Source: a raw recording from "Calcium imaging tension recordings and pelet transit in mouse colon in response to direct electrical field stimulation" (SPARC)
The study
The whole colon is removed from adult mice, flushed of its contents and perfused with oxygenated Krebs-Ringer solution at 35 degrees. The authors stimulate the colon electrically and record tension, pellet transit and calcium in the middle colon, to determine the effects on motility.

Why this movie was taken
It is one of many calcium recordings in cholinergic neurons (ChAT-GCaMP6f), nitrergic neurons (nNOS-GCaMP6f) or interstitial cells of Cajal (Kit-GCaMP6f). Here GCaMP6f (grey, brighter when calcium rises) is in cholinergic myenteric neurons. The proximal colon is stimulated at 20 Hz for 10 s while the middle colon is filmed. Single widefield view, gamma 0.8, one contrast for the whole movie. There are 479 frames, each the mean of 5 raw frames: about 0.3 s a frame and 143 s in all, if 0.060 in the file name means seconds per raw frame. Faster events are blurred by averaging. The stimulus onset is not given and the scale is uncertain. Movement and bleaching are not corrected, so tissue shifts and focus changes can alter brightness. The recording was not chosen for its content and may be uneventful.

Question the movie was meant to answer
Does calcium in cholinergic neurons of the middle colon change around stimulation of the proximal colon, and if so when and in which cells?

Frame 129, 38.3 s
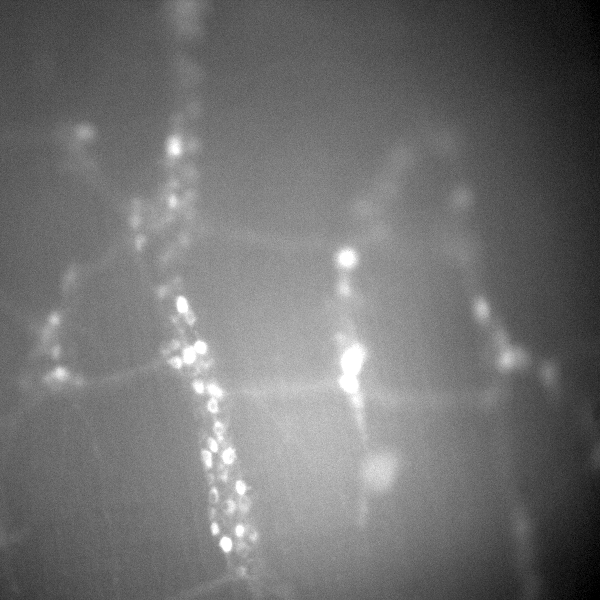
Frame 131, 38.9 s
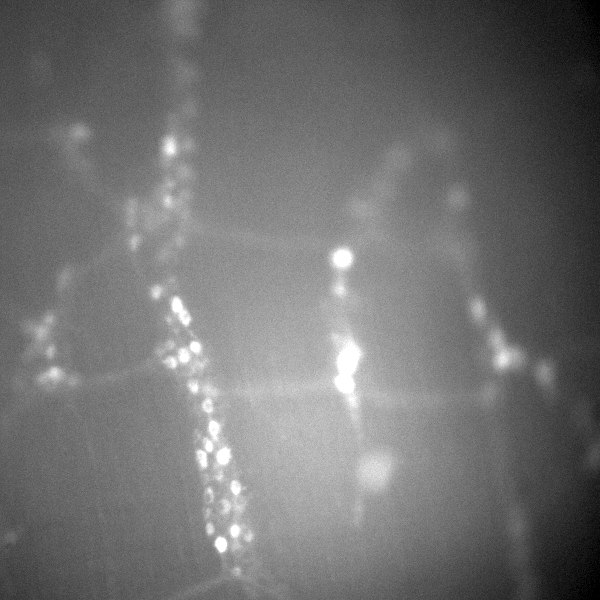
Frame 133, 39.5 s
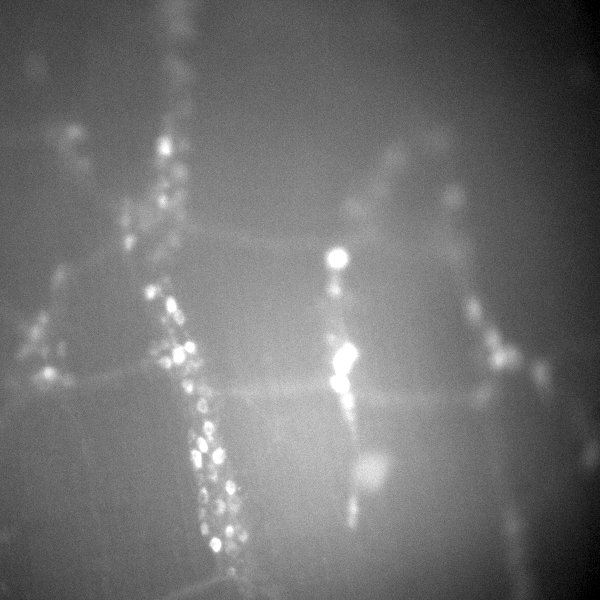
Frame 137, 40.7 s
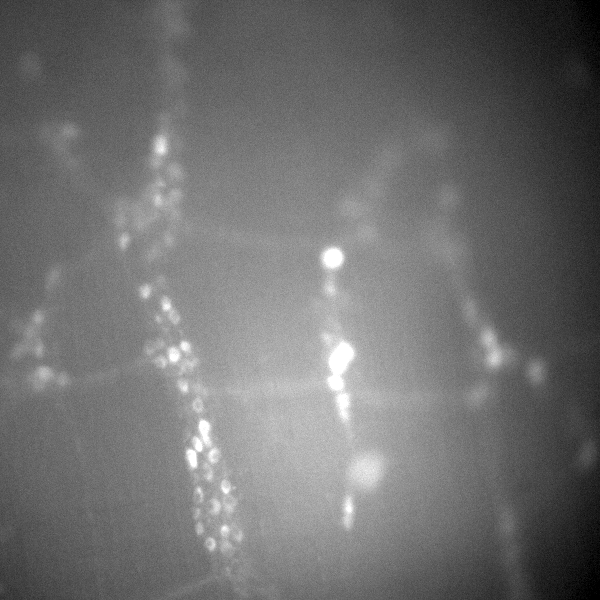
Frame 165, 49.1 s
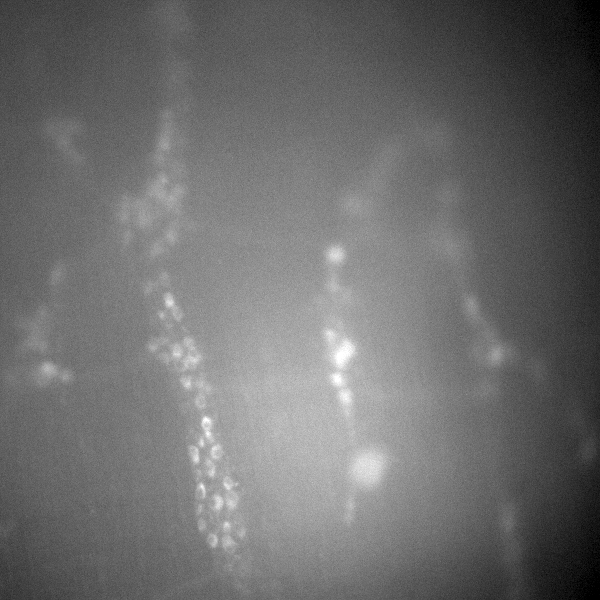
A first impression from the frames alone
A tract-entry neuron fires for longer on its own than during the evoked event. Position relative to the top pair of somata and the same elongated, pointed outline indicate that the soma bright at 73.3 s, 97.8 s and 38.3 s is one neuron; the notes treated these as separate cells. During the network event its calcium is intense for only about 1 s (37.7 to 38.6 s, faint by 38.9 s), while the tracts stay active for roughly another 10 s. Later it stays raised for about 3 s without network drive, at 70.9 to 73.9 s and 95.5 to 98.7 s. A cell able to sustain 3 s bursts but silenced after 1 s of strong drive is more easily explained by inhibition recruited with the drive than by simple intrinsic fatigue. Depolarization block or stronger afterhyperpolarization after intense firing remains possible. It could be a neuron class gated off during descending activity.

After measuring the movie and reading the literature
Evoked burst is split, not clearly cut short
One gut neuron followed through a whole movie answered the stimulus with two brief calcium peaks spanning about 2.3 seconds; two of its three unprompted bursts were somewhat longer and unbroken but the third was a single brief peak, so one trial does not show that the stimulus cut its firing short.

What cannot be done comes first: there is one cell, one evoked trial and no drugs, and the peaks are clipped, so no cause for any difference between evoked and spontaneous firing can be tested.

The first reader proposed that a neuron at a tract mouth bursts for about 3 s on its own but only about 1 s when driven, because of inhibition. The identity is right: registration places the soma at one position at 38, 71-74 and 96-98 s, and its two lobes rise and fall together in 4 of 4 events.

The duration contrast is weaker than claimed. The evoked response has two peaks, at frames 124 and 128, inside a span from 123 to about 131. At +20 grey levels it lasts 2.33 s, against 2.67 and 2.77 s for two spontaneous bouts and 1.07 s for a third, at 18.5 s, that the reader missed. So it is shorter than 2 of 3 spontaneous events and longer than 1 of 3. The stills skipped the first peak.

Evidence also goes the reader's way. The evoked bout is shorter than both long spontaneous bouts at every threshold. When neighbour light is reduced, by subtraction or by using the far side of the soma, it separates into two peaks of roughly 0.8 and 1.2 s at +20 to +25, while the long spontaneous bouts stay unbroken at 2.2-2.6 s. The evoked shape therefore differs from 2 of 3 spontaneous bouts, but each evoked peak resembles the third. Later bouts may look wider because baseline brightness rose after the tissue moved.

The cell is silent after about 39 s while some neighbours continue, two to about 49-50 s. Early stopping is common: 6 of 14 responders here, this cell included, and 4 of 12, 3 of 9 and 5 of 14 in three other ChAT movies were active for 3.3 s or less before the contraction. Longer spontaneous than evoked firing was not convincingly repeated (0 of 3 movies; mostly untestable).

The probable source paper, PMC11937701, matched by design, reports quick cholinergic responses to proximal stimulation, transient stimulation-locked responses and sporadic spontaneous activity. I found no within-cell burst comparison in the passages read. Published mechanisms that could end a train response early exist, but nothing here selects inhibition over adaptation or input that simply stops.

Verdict: a correctly re-identified cell with a split, early-ending response of a known kind; inhibitory gating is untested and has lost its main premise, because brief firing also occurs without the stimulus.

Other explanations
These overlap, as cellular causes of the early stop. 1) Inhibition or slow synaptic suppression recruited with the drive (about 10%): compatible with the split, early-ending response and with published mechanisms; not singled out by any measurement, and the 1.07-s spontaneous event removes the premise that only driven bursts are brief. 2) Adaptation, afterhyperpolarisation, depolarisation block or synaptic rundown: compatible; untestable, because clipping hides whether evoked firing was stronger. 3) Brief or intermittent synaptic input that stops: compatible with the two peaks and with staggered onsets among neighbours. 4) Motion or focus shortening the evoked bout (about 10% as a contributor): tissue has moved 12 px by frame 130 and 25 px by 140, but registration holds and adjacent somata keep their outlines. 5) Late bouts widened by better focus (about 15% as a contributor): baseline rises from 47 to 59. 6) Different cells: made unlikely by checks.

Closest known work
Nearest: PMC11937701 (opened; passages read): same tissue and reporter and the same proximal stimulus; reports quick cholinergic responses to proximal EFS, transient stimulation-locked responses and sporadic spontaneous activity. Left as new: only that one such cell gave a split, early-ending evoked response and two longer unbroken spontaneous bouts (1 trial). The neurons it reports shutting off at contraction are nitrergic. PMC4639702 (opened; passages): GCaMP3 in mouse colon; individual and long transients, and oral elongation appears to suppress some neurons; different stimulus. PMC8365335 (opened; passages): ChAT-GCaMP6f colon; half-decay about 0.55 s for single transients, which fits the short 18.5-s event. PMC5816811 (opened; passages): GABA-C blockade enlarges responses to 20-pulse trains in mouse ileum; amplitude, not burst length. PMC9232139 (opened; abstract and introduction passages): slow EPSPs first excite, then suppress fast-EPSP-evoked activity, tested in mouse colon.

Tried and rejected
Splitting the two lobes into two cells: r at least 0.992. A first combined population script printed nothing; rerun per movie. Whole-record analysis in other3 and other4 rejected: tracking fails near 50 s and baseline edges create false 6-s bouts. Replaced by a pre-contraction analysis, which recovers the focal cell at 2.4 s evoked and 1.2 s at 18.5 s (positive control). In main, 0 of 8 ROIs with both kinds of event had a longer spontaneous bout in a check, and 0 of 5; these include the focal cell twice, tied at 2.7 s by local-annulus thresholding. Neighbour-light test: 20% subtraction exceeds the measured bleed, so only 10% is used. Amplitude and integral comparison rejected because of clipping. Excerpting: the reader's still frames skipped the first evoked peak and the 18.5-s event. Averaging 5 raw frames (0.3 s) cannot create a 1-s against 2.7-s difference but could hide faster spikes; clipping flattens peaks, and single-plane widefield adds neighbour light.

